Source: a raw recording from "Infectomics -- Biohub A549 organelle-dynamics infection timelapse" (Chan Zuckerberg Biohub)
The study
Live A549 human lung adenocarcinoma cells carrying fluorescent organelle reporters are imaged over time on Mantis, a label-free and light-sheet microscope, uninfected or infected with Zika or dengue virus. With this marker there are 12 uninfected, 6 Zika (MOI 5) and 12 dengue (MOI 5) fields.

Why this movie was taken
It is one of the uninfected control fields (no virus or vehicle added), a baseline for the infected wells. It was not chosen for what it shows and may be uneventful. Top panel: fluorescence, green = G3BP1, a cytosolic protein that gathers in stress granules. Magenta is the listed viral sensor, but this well shows only background there and its cells appear to lack it. Bottom panel: label-free phase of the same field, one plane. Scale 0.183 µm per pixel; 44 frames, 27.6 min apart, from 4 h to 23.8 h after the other wells were infected. Fluorescence is a projection that may not span the full cell depth, shown with gamma 0.7 and fixed contrast; the brightest parts can saturate. Bleaching, drift and focus are uncorrected. Fields of one well may overlap.

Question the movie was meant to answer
How do G3BP1 distribution, cell shape and cell number behave over about 20 h without virus?

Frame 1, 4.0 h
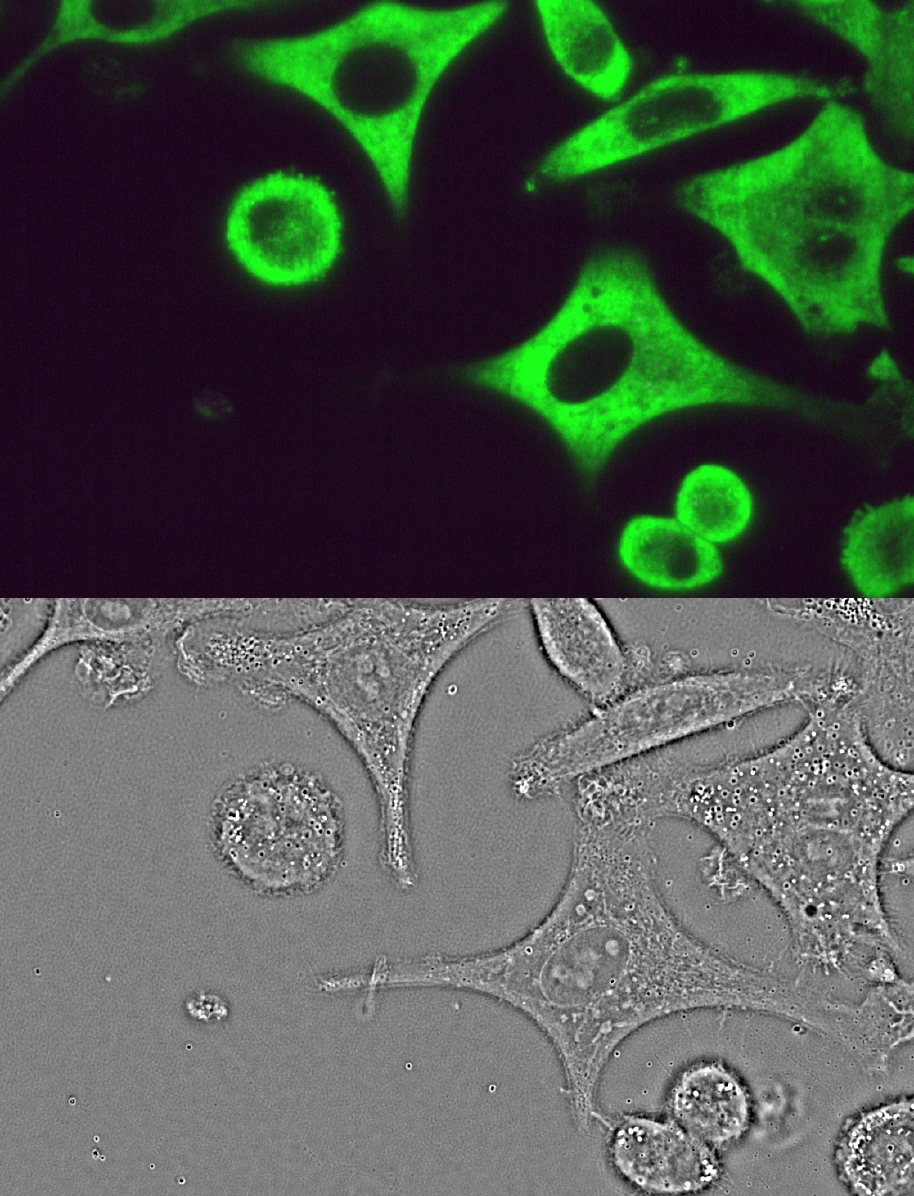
These A549 cells, a lung adenocarcinoma line, carry labelled G3BP1, an RNA-binding protein that normally stays dispersed in the cytosol. In other work, stress that stalls translation initiation releases mRNA from polysomes, and G3BP1 binds it and condenses into stress granules; flaviviruses such as Zika and dengue often blunt that response. This uninfected field asks how G3BP1, shape and number behave when cells only crawl, divide and grow in culture.

The cells now look largely unstressed by this measure: G3BP1 fills the cytoplasm with at most fine mottling and no clear large granules. It is kept out of the nucleus, which is a sharp dark oval in the central cell, where phase shows several nucleoli, as expected of a cell transcribing ribosomal RNA. Small round gaps in that cell's G3BP1 are probably vacuoles or lipid droplets displacing cytosol.

The spread cells are anchored by long tapering processes, with open substrate around them for migration. A broad cell at the right has two nuclear regions, so it may be binucleate or two overlapping cells. Several cells are rounded: a spiky-edged single cell and a touching pair. The pair could be recent daughters, but at least one already has a G3BP1-poor nucleus, and weak attachment would also round them; later frames should decide.

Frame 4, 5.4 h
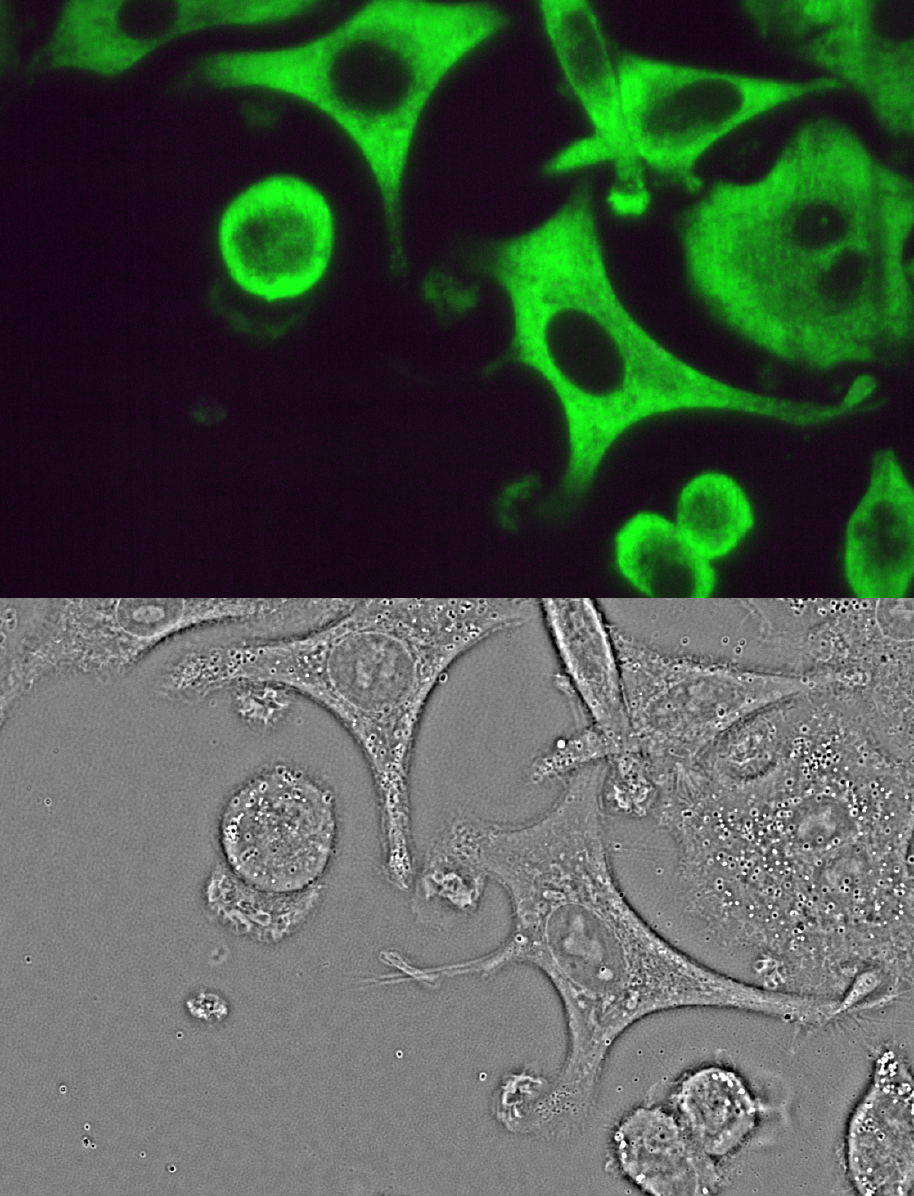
The cells are remodelling their adhesions and changing direction rather than responding to stress: G3BP1 stays diffuse, with no granules, and no cell divides. The central cell shortens its long side process to a thin, forked remnant while pushing a broad new protrusion toward the upper neighbours and forming ruffles at two of its tips. Its nucleus turns by very roughly a quarter turn, probably as cytoskeletal forces shift with the new polarity. Ruffles are typically driven by Rac and Arp2/3-dependent actin assembly, and their faint G3BP1 fits thin sheets holding little cytosol.

The broad cell gives up its pointed corners, mostly between 4.5 and 4.9 h, and fans out a rounded lamella. Its two nuclei stay paired within one cytoplasm, favouring a binucleate cell. A slender cell above extends across its neighbour, ending in a G3BP1-rich ruffled tip.

The lone round cell loses its spikes and puts out a ruffled skirt by 5.4 h, suggesting that it is starting to spread. The round pair stays in contact and does not spread, so its origin remains open.

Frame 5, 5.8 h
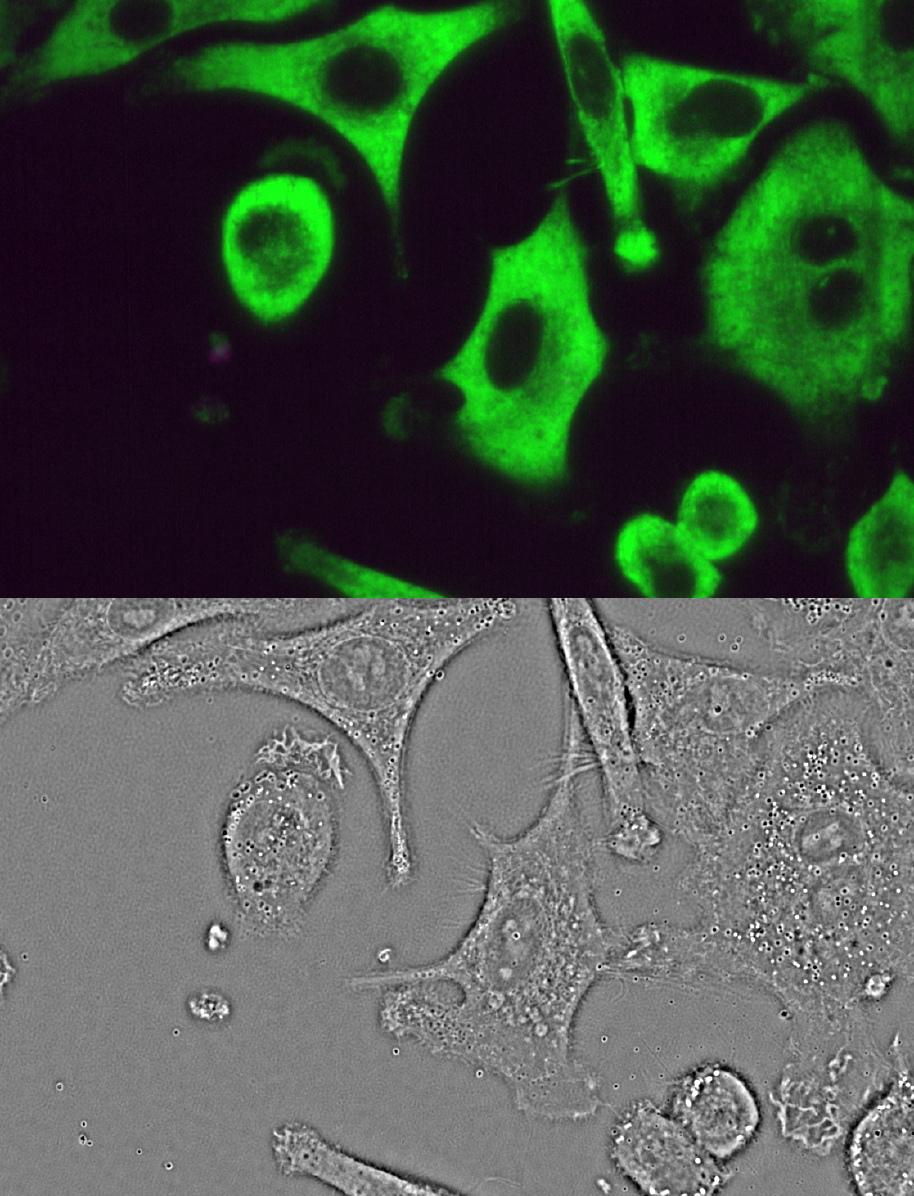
The central cell has let go of its trailing attachments and recoiled. Its long process beneath the binucleate cell is withdrawn within one 28-minute interval, leaving a compact, angular body with a broad lamella on the side facing away from that cell. The protrusion toward the upper neighbours narrows to a point, with fine fibres along the vacated edge, likely retraction fibres. Such fast release typically involves RhoA/ROCK-driven myosin contraction and adhesion turnover. G3BP1 stays diffuse, so this large shape change brings no visible stress-granule response.

The oblique neighbour that the slender cell crossed probably withdraws its arm, as only thin threads remain on the far side of the slender cell, and its body becomes more oval. The triangular cell nearer the lone cell keeps its shape. The binucleate cell, or an adjoining cell, spreads thin ruffled sheets that hold little G3BP1.

The lone round cell elongates, and its ruffles now lie on the side opposite the earlier skirt, so it is spreading without a settled front. The round pair barely changes. An elongated cell enters from below, so cell number here partly reflects migration.

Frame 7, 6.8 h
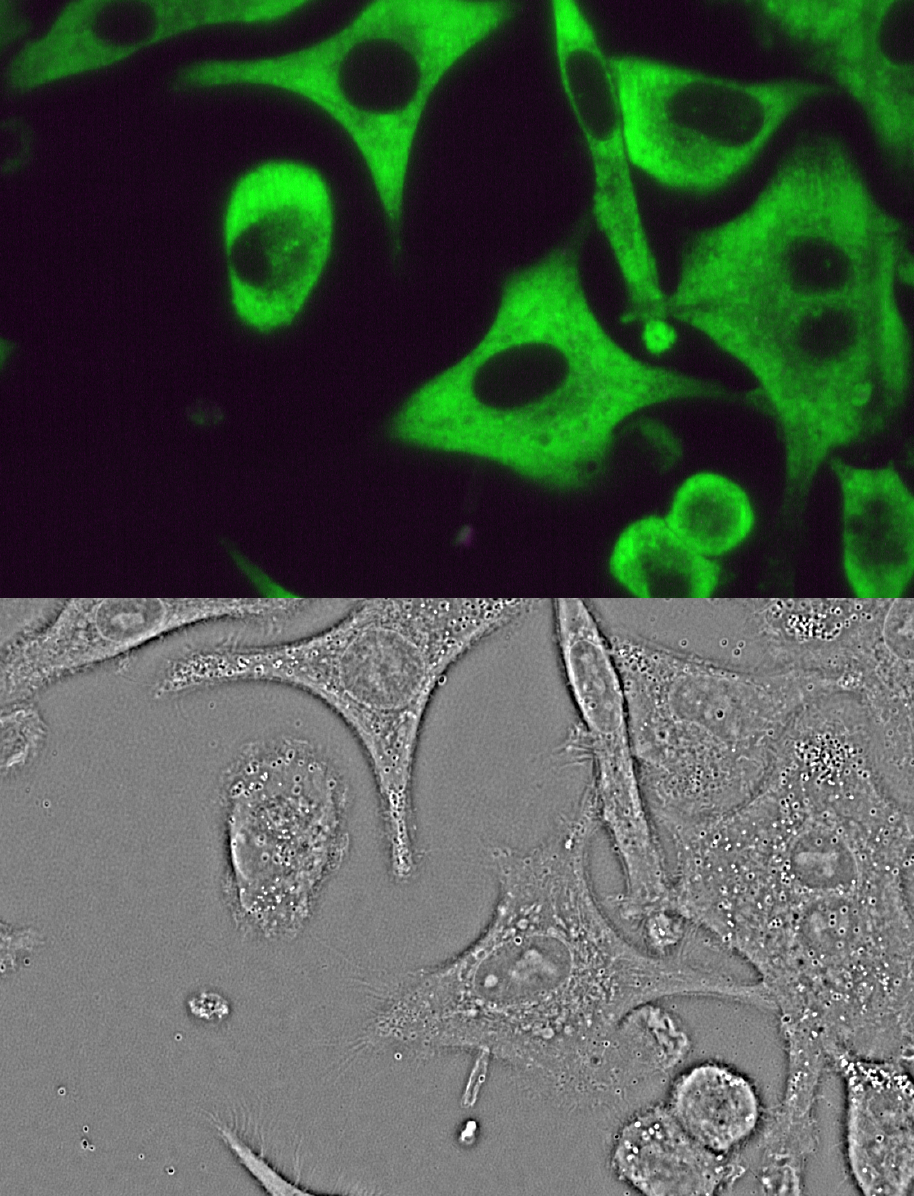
The central cell is choosing a new axis, probably steered partly by contact with its neighbours. By 6.3 h it has an arm reaching the binucleate cell, growing from where a thin ruffled sheet lay at 5.8 h, so that sheet was probably its own. Its nucleus turns in step, aligning with the new long axis. On the opposite side, its ruffled lobe comes close to the ruffled front of the elongated cell at 6.3 h. By 6.8 h both have withdrawn, the elongated cell to a thin tail with retraction fibres. This fits contact inhibition of locomotion, though actual touching is not certain. The central cell then ruffles near the round pair.

The binucleate cell draws its rounded lower edge into a tapering process and meets the slender cell's tip with a short spike.

The lone cell loses its ruffles and flattens at its rim, while its nucleus moves off-centre, consistent with spreading. A few fine G3BP1 specks lie beside that nucleus, too few to call a stress response. Elsewhere G3BP1 stays diffuse, and no cell divides.

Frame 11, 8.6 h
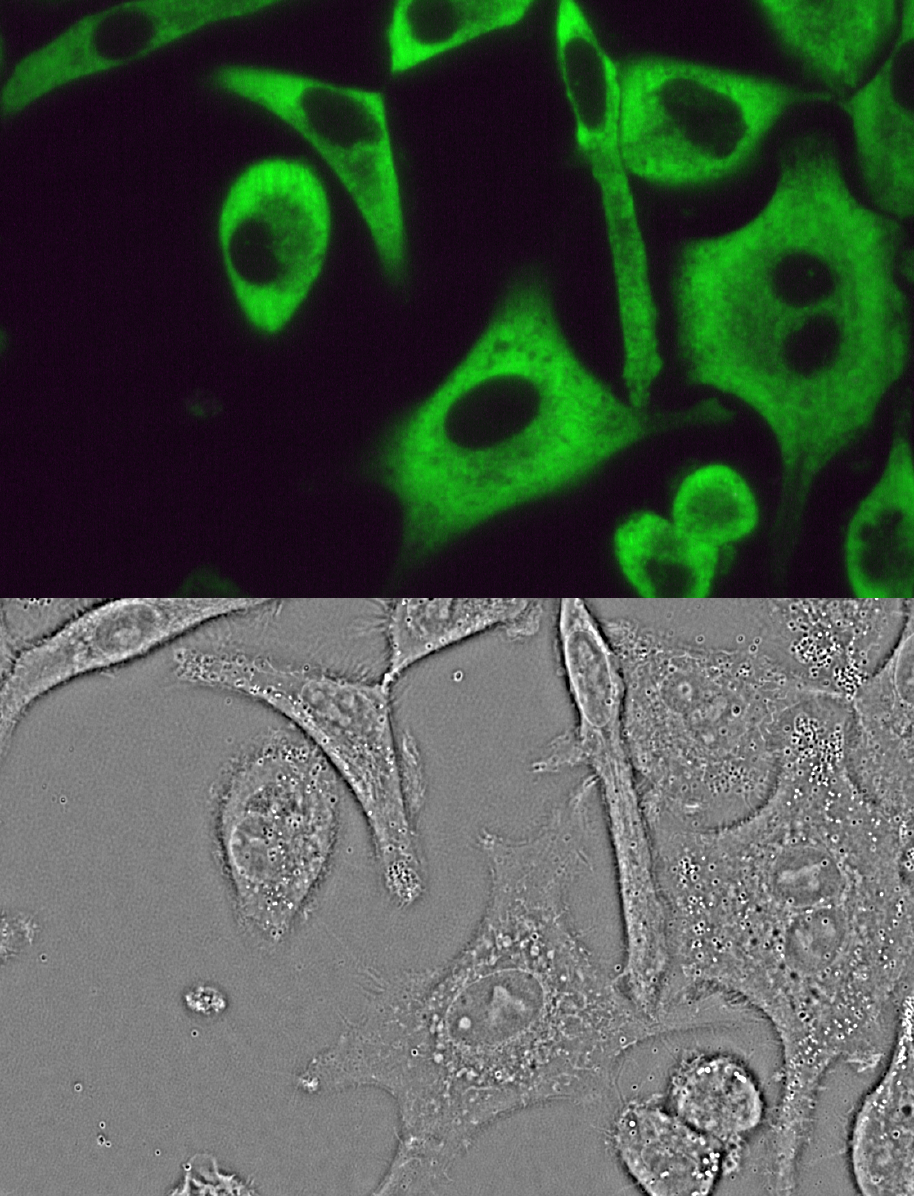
The triangular neighbour divides, the first division seen in this field, adding a cell that did not migrate in. At 7.2 h it has rounded up, and G3BP1 fills the former nuclear space except for a dark bar, probably the metaphase chromosome plate excluding the protein after envelope breakdown. Retraction fibres still mark the mother's old arms. By 7.7 h two daughters have separated and one has already re-extended arms along those tracks, which suggests that residual adhesions guide respreading. Both show G3BP1-free nuclei by 8.6 h, and they still meet at a narrow point, possibly an abscission bridge. G3BP1 forms no clear granules through this.

The round pair still has not spread, while these daughters respread within about 28 minutes, so the pair is unlikely to be recent, healthy daughters.

The central cell ruffles on its free side at 7.2 h, then builds a new arm there as its arm toward the binucleate cell narrows and pulls back. The lone cell tapers into a teardrop, suggesting early polarity.

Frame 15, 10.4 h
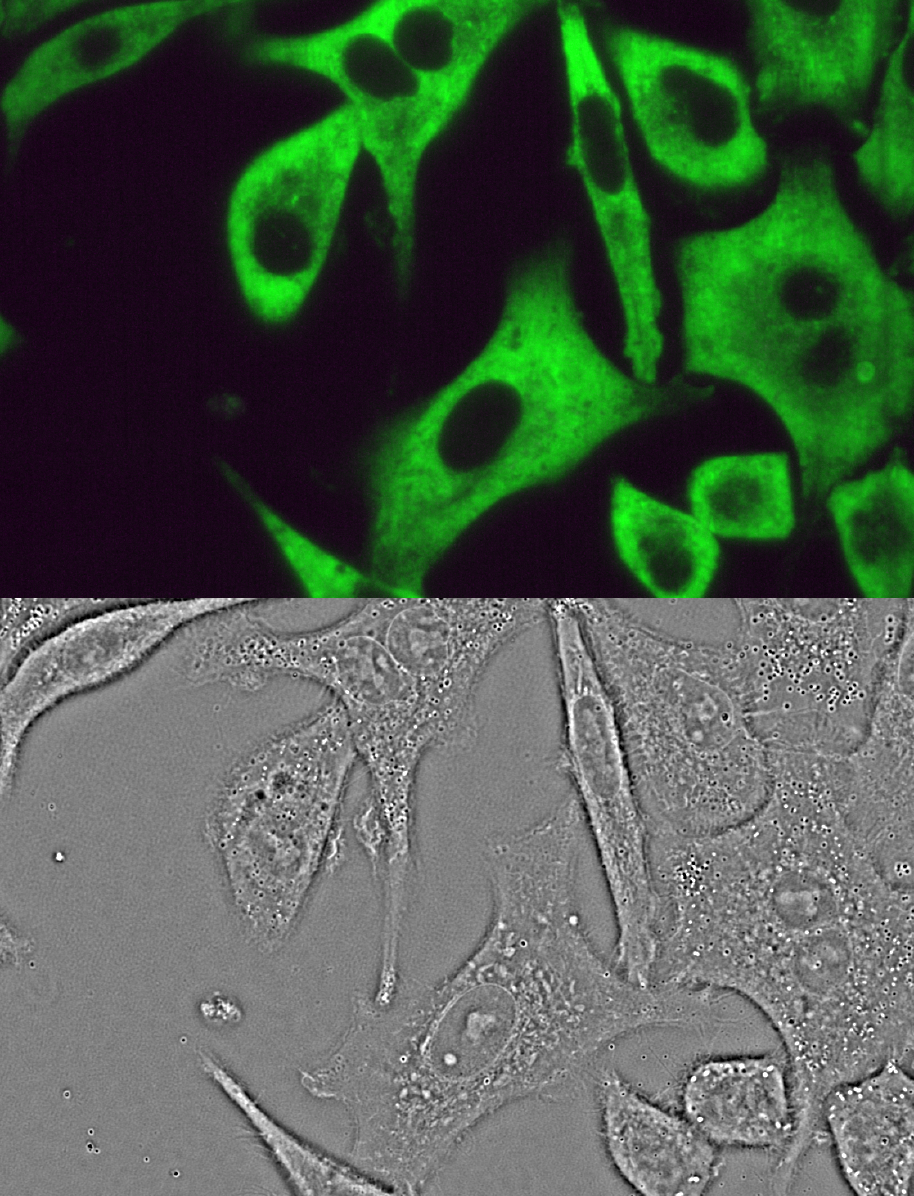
The two daughters of the 7.2–7.7 h division may be rejoining. Their cell bodies close in from 9.5 h, and by 10.4 h their nuclei lie side by side in apparently continuous G3BP1, with no clear border in phase. If they never completed abscission, the furrow could be regressing to leave a binucleate cell, but one daughter sliding over its sister would look similar. Meanwhile the lower daughter draws out a thin arm toward the central cell, and the lone cell extends to touch that daughter.

The round pair finally spreads from 9.1 h, one cell tapering to a teardrop and the other becoming angular. They are viable after all, so my doubt about their health was wrong; their origin stays open.

A compact cell near the bottom edge leaves fine fibres as it recoils by 9.5 h, then stretches into a spindle. The central cell mostly holds its shape.

G3BP1 stays diffuse. The binucleate cell gains a single round, rim-bright spot by 10.0 h, perhaps cytosol around a vesicle, and the lone cell keeps a few juxtanuclear specks; neither resembles a widespread stress-granule response.

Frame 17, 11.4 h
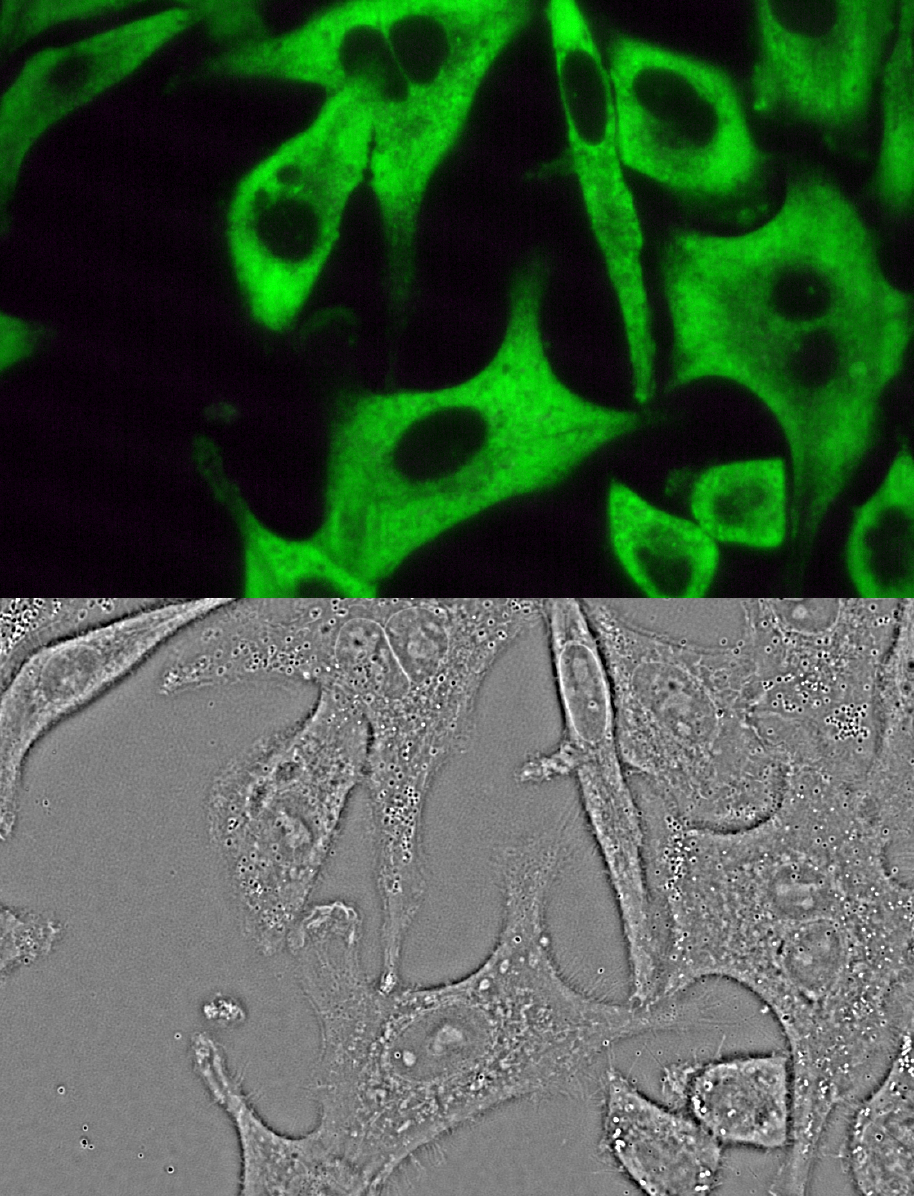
The sister cells from the 7.2–7.7 h division now look more like one cell with two nuclei than two cells pressed together. Their nuclei stay side by side, and G3BP1 runs around both without a break. The sharp phase line between them, matched by a thin strip of G3BP1, spans only the stretch where the nuclei face each other and does not reach the cell edge. It therefore probably marks two abutting nuclear envelopes rather than a cell border. This favours furrow regression, though close overlap would look similar. The lone cell has also moved up against them, and G3BP1-free round gaps beside its nucleus are clearer, probably vacuoles.

The central cell is repolarizing. Its arm toward the upper neighbours narrows and its right-hand process thins, while by 11.4 h it extends a broad, ruffled lamella toward the lone cell. Its nucleus turns with this. Parallel dark streaks in its G3BP1 may be actin bundles excluding cytosol.

A ruffled protrusion beside the slender cell, present on and off since 7.2 h, grows again from 10.9 h. In phase it crosses the slender cell and reappears on the other side at the oval neighbour, so it is probably that neighbour's probe passing over or under the slender cell. The slender cell's nucleus shifts toward its upper end.

G3BP1 remains diffuse, and the binucleate cell's rim-bright spot fades, arguing against a persistent granule. No cell divides.

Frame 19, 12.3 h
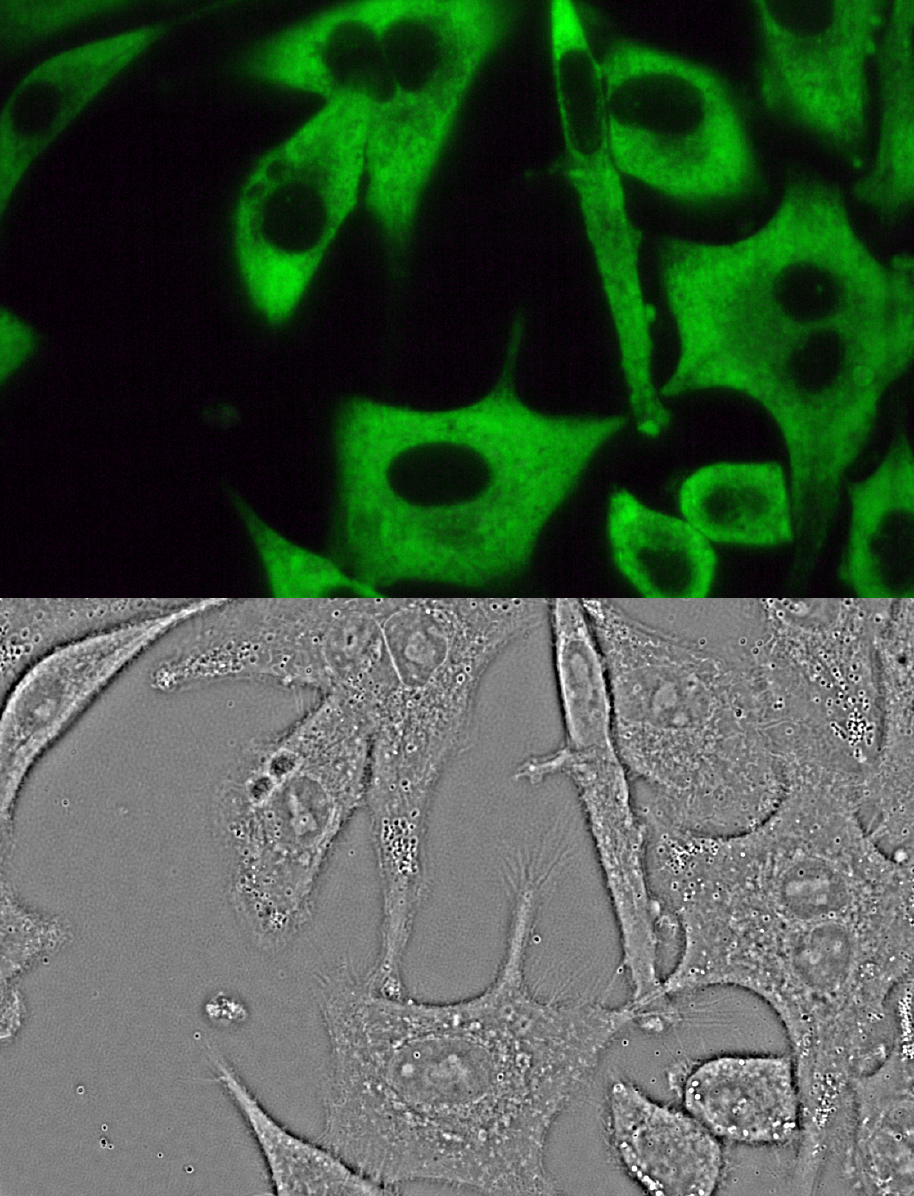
The central cell abandons its newest front and spreads on the opposite side, so the ruffled lamella at 11.4 h was a brief probe rather than a settled repolarization. That lamella is gone by 11.8 h. The upper arm shrinks to a thin stalk with a fan of probable retraction fibres, and the side process shortens by 12.3 h. The cell broadens downward and its nucleus moves that way, turning nearly horizontal, as expected if actomyosin pulls the nucleus toward the new, wider body. Contact with the daughter's arm, whose tip still meets its upper edge, may favour this turn. The elongated cell below also loses its ruffled tip.

The slender cell's lower tip advances with small ruffles where that side process withdrew, while the protrusion that crosses it, probably the oval neighbour's, thins.

The lone cell's vacuoles sharpen into two phase-dark compartments from 11.8 h, matching gaps in G3BP1; fluid uptake or vacuole fusion is possible. The line between the sisters' nuclei persists, but it still ends where the nuclei end and G3BP1 stays continuous around it, so a shared cytoplasm remains the better reading. G3BP1 stays diffuse, and no cell divides.

